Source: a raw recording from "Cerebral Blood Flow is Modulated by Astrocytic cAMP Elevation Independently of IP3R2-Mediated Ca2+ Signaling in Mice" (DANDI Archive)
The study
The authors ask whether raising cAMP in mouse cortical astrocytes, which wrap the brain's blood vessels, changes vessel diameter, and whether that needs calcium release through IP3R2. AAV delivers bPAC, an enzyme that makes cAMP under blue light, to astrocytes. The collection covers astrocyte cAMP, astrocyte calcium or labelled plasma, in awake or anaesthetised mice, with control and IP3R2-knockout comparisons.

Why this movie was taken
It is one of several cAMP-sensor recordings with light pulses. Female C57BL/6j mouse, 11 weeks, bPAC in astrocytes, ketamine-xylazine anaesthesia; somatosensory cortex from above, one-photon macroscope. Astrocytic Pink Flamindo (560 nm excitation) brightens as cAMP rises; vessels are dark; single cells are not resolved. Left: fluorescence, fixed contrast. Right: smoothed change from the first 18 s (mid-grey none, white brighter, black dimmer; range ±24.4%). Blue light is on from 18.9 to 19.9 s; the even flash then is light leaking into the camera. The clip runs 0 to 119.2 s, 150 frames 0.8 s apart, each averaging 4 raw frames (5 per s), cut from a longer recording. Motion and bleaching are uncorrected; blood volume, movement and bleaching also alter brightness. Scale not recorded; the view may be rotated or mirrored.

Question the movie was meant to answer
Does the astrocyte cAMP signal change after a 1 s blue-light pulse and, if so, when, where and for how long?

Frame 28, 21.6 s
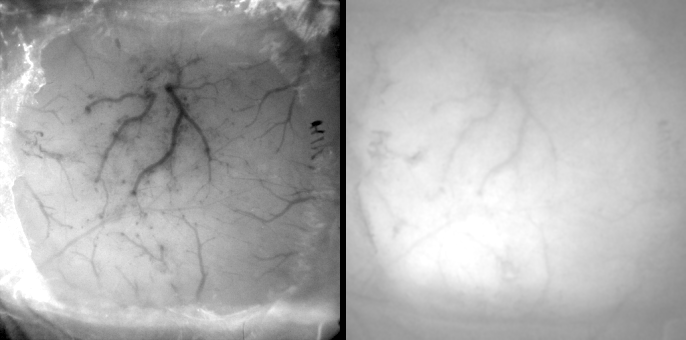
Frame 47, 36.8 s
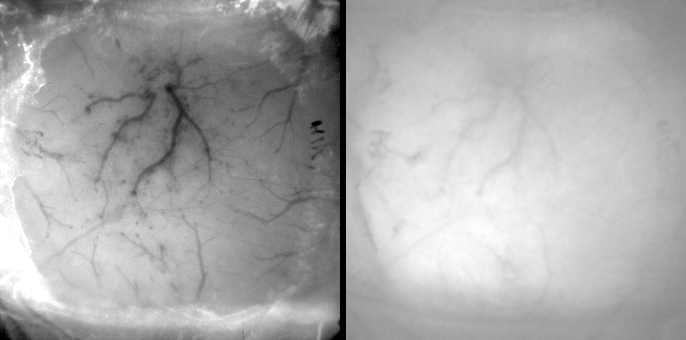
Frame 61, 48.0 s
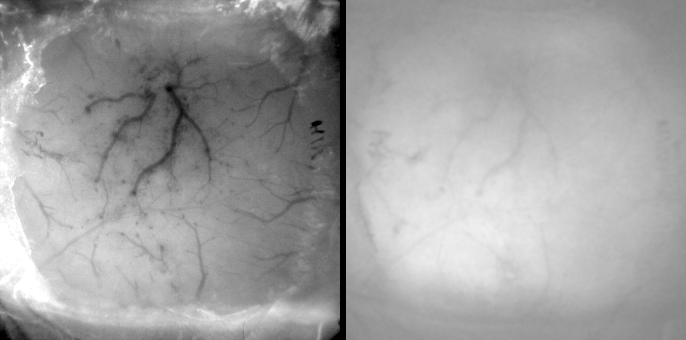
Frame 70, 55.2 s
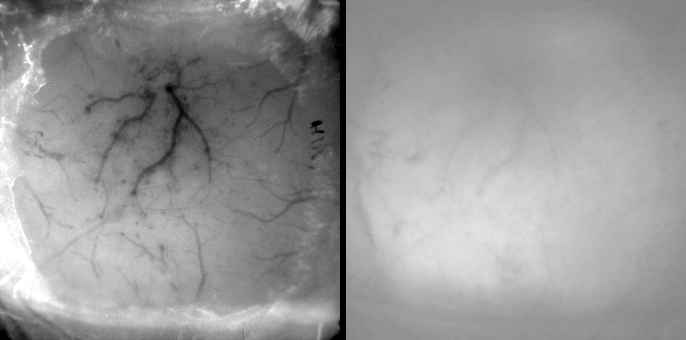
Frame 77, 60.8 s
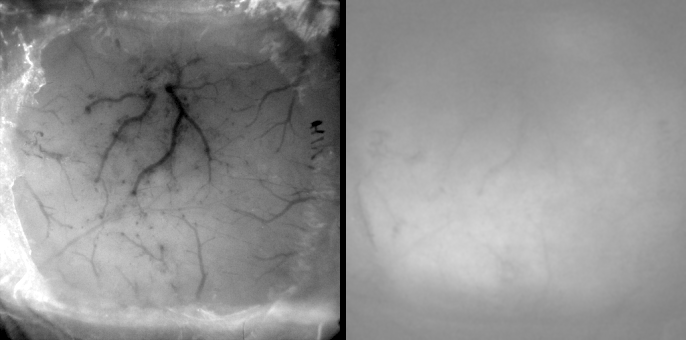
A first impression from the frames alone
Recovery looks like one exponential cAMP clearance (about 9 to 14 s e-fold) read through a saturated sensor, so plateau length may report the hidden peak. Seen: the signal is near maximal within about a second of light-off, stays flat to about 31 s, then falls with a speed that increases and peaks at a different time in each region. Measurements in the notes give three rough estimates of clearance. (a) The root loses about a third of its remaining signal in 5.6 s (60.8 to 66.4 s), an e-fold time near 14 s. (b) Beyond the vessel ends the tail falls from nearly two-fifths of its maximum at 72.0 s to about 4% at 79.2 s, roughly 9 to 10 s. (c) A 200 ms pulse in the same mouse halved about 20 s earlier; if cAMP made scales with the fivefold difference in light, 20 s / ln 5 is about 12 s. Inference: the estimates agree roughly, so regional timing may be mainly a delay set by the logarithm of hidden peak cAMP. The 13 s lag between root and far cortex would then mean about a threefold difference in effective peak. The notes suggest saturation but do not test it as a common time shift. Caveats: bPAC output may not scale with pulse length, the decay of bPAC and of cAMP cannot be separated, and display clipping and drift affect the values.

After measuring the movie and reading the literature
Longer light pulse stretches cAMP recovery, one mouse
In the one mouse given two light-pulse lengths, the fivefold longer pulse stretched the whole recovery of the astrocyte cAMP signal almost twofold instead of only delaying it, so one fixed clearance rate read through a saturated sensor does not fit, though the cause and its generality are untested.

What is missing comes first: there is one 200 ms recording, from one mouse, with no documented recording order, no graded series and no drug or second sensor. The cause of the effect below is therefore untested.

Astrocytes carrying a light-driven cAMP enzyme were pulsed with blue light. The cAMP signal rose within about 3 s, stayed flat to about 31 s, then fell, first near the root of the vessel tree and last in far and lateral cortex. The first reader proposed one exponential clearance behind a saturated sensor, so that delay would report the logarithm of the hidden peak.

The description holds. Half-recovery runs from 52 to 69 s and the tail e-fold is about 10.6 s. Four of four other bPAC movies show the plateau and staggered fall; the one control does not. Within a movie, shifting one region's curve with a free gain matches another to 0.4-1.7% of peak in this mouse and 1.4-3.7% in two others. A pure shift is clearly worse for the earliest regions, so the regional part is only partly supported.

The dose test goes against the idea. A 200 ms pulse in the same mouse half-recovers about 20 s sooner, as claimed. But a fixed exponential predicts the same tail and width at both doses; the tail is 6.0 s against 10.6 s and the fall 14.3 s against 26-27 s, longer after 1 s in 537 of 537 blocks against both 1 s movies. Stretching time by about 1.9 beats shifting, even with free gain, in 537 of 537 blocks, and on synthetic fixed-rate data the same test picks the shift in 180 of 180 runs. The stretch fits about as well as the two 1 s repeats agree. Blocks share one mouse and are not independent.

Processing is unlikely to have made this. Averaging to 0.8 s is short against these times; display gamma does not enter the right panel; smoothing and scattered light mix neighbouring regions alike at both doses, though they may blur regional tails. The 119 s excerpt ends after recovery in these three movies, and four drift treatments keep the difference.

Slower recovery after a longer pulse could mean clearance slows with load or with time; clearance and enzyme switch-off cannot be separated. Against load alone, late regions lack slower tails; in four of five bPAC movies early regions have them. The main ordinary rival is a changed animal state in the 200 ms run. The 1 s repeats agree within 1%, and brightness suggests 248 lay between them, but that is inferred.

Nearest known: bPAC with Pink Flamindo in HeLa cells, where duration grows with light. New here is only the stretch in one mouse in vivo. The source paper was not found or read.

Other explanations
1. One fixed exponential behind a saturated sensor (first reader): 20 s / ln 5 = 12 s agrees with its tail estimate, but tail, width and regional lag (6.1 s vs 12.6-13.1 s by pure shift) all differ between doses. About 0.08.
2. Different animal state in the single 200 ms recording (anaesthesia, temperature, adaptation): would scale all times alike, as seen, and leave regional shifts intact. Against: the two 1 s runs agree within 1% (ratio 0.991), and baseline brightness 5139, 4842, 4342 for 247, 248, 246 would put 248 between them if it fell by bleaching; 246 is named LED1s_2. Order is inferred. About 0.3.
3. Linear but non-exponential decay (for example near a power law, or several steps including bPAC switch-off): can mimic the stretch when the sensor curve is free. Not excluded; inside the 0.5.
4. Saturated (zero-order) phosphodiesterase alone: longer after a bigger load, but a dose-independent late tail unless many loads are mixed. Partly possible.
5. PKA switching phosphodiesterase on: wrong sign as the dominant effect.
6. Unsaturated 200 ms peak: raw dF 0.62 of 247 but 0.97 of 246. Shift with free gain, or gain limited to 1-1.6 (rms 0.039-0.043), still loses in 537 of 537 blocks.
7. Bleaching, motion, blood volume: control shows no such transient. Drift treatments: early, late and pooled 1 s tails 8.5-18.4 s against 4.3-7.8 s. Blood volume was not measured separately.

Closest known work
PMC5544736 (passages opened), nearest: Pink Flamindo with bPAC in HeLa cells; peak amplitude and duration depend on light duration; Kd 7.2 uM; saturates with forskolin plus IBMX. Same sensor and enzyme, and duration growing with light is known. Left as new: in astrocytes in vivo, one mouse, the dose difference is a stretch rather than a shift; and the regional delays.
PMC8522238 (passages opened): longer pulses give larger and longer cAMP-evoked currents in hippocampal neurons; bPAC half-decay 10 s after a 50 ms flash. Different cell and reporter; no shift-stretch test in the passages read.
PMC3831346 (abstract only): striatal cAMP biosensor transients and phosphodiesterase 2; different cells and stimulus.
PMC4298566 (abstract only): bPAC in mouse sperm.

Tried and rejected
Clipping as the source of the plateau: too few pixels, unclipped regions equally flat. Motion. Drift choice. Shift with gain limited by the search range: my first version hit its edge, so it was rerun wider and still lost. Insensitive test: excluded by synthetic positive control. Logit slopes depend on the true ceiling and were uneven; not relied on. Peak dF/F as saturation gauge: two 1 s runs differ by 25% with the same timing.
Went against my reading: early regions have slower, not faster, tails in 4 of 5 bPAC movies; pure regional shift is worse than stretch for the earliest regions of 246 and in some regions of the other movies; width of fall grows with t50 inside every bPAC movie; the raw amplitude ratio of the doses is inconsistent; the e-fold with other drift models reaches 18.4 s in one early-region case.
Ten literature searches found no shift-against-stretch test; limited searches, not proof of absence.

